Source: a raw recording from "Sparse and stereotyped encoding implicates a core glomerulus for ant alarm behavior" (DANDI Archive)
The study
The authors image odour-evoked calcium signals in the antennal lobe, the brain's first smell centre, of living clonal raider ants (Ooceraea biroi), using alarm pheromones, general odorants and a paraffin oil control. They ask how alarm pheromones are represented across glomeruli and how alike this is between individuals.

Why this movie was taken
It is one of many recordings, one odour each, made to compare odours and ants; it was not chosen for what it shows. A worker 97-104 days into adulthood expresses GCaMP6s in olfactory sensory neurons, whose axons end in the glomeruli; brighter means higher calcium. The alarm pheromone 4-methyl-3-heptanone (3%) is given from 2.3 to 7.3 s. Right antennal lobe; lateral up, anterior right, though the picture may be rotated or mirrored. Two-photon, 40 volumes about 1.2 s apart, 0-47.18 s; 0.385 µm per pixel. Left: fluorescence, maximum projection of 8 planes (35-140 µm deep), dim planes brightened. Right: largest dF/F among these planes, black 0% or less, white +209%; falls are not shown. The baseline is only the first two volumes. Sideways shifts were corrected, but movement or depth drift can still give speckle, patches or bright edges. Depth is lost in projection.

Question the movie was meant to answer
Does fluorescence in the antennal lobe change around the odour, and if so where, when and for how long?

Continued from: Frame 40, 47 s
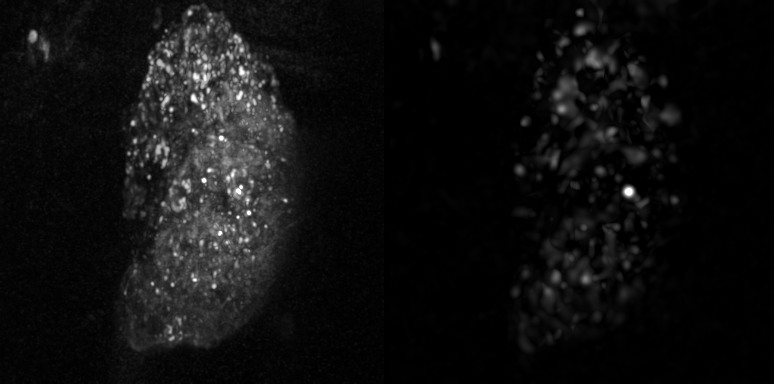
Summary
In the antennal lobe, sensory axons sort odour information by glomerulus. Odour-driven firing should raise calcium in their terminals, and GCaMP6s reports this input, not the lobe's output. The brain keeps moving in depth, from before the odour onward, and scatters false gains across the lobe. At 5 s no glomerulus responds. At 6 s, with the odour on, the main anterior glomerulus brightens at a depth where it was quiet at 2-4 s, and it reaches about 105% dF/F by 8-10 s. A smaller gain at the lobe's medial end rises with it and fades sooner. At 11 s the brain is back at baseline depth and four compact territories stand out: the main glomerulus, its lobed neighbour, a polygon farther lateral and a posterior lateral patch. At matching depth the main glomerulus falls from about 110% at 11 s to 25% at 28 s, while the posterior lateral patch falls less. By 46 s the main glomerulus is within a few percent of baseline, at a roughly comparable depth.

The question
Yes, for a few glomeruli. Fluorescence rises in about four territories, perhaps five, while most of the lobe stays near baseline. The main glomerulus, in the anterior medial half, starts between 5 and 6 s, peaks at 8-11 s, halves by about 22 s and is probably near rest by 46 s. In another recording of this ant with the same ketone, the same glomerulus and the posterior lateral patch both rise at 5-6 s, and the main one decays over a similar 20-30 s. The lobed neighbour is absent there and the polygon brightens only late, so these two are less secure. Such sparseness agrees with published work, in which this ketone activated a median of two regions in two-month-old ants (PMC11265976). No paraffin oil trial was available, so an effect of the air pulse itself is not excluded.

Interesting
1. The main glomerulus forms a ring at 11 and 28 s, in fluorescence as well as dF/F, and also in the other recording as it first brightens. Its sensory terminals might occupy an outer rind, or an unresponsive core might dilute the signal. Good confidence in the ring, low in its cause. Test: high-resolution stacks with sensory-axon and synaptic labels.

2. Calcium outlasts the odour by about 20 s, longer than GCaMP6s decay alone usually explains, and does so in both ketone recordings. Lingering pheromone, slow receptor shut-off or presynaptic calcium handling could sustain it. Moderate to good confidence. Test: measure odour at the antenna with a photoionisation detector and record sensilla.

3. A compact spot beside the main glomerulus brightens between 10 and 17 s and stays bright to the end. It was weak at 8-10 s at the same depth, and it changes once more without a clear tissue shift, so movement explains it only partly. It could be a few persistently active terminals or a mobile granule. Low confidence. Test: image with a calcium-insensitive reference. By contrast, the spot medial to the main glomerulus is present before the odour in both recordings and is probably a granule.

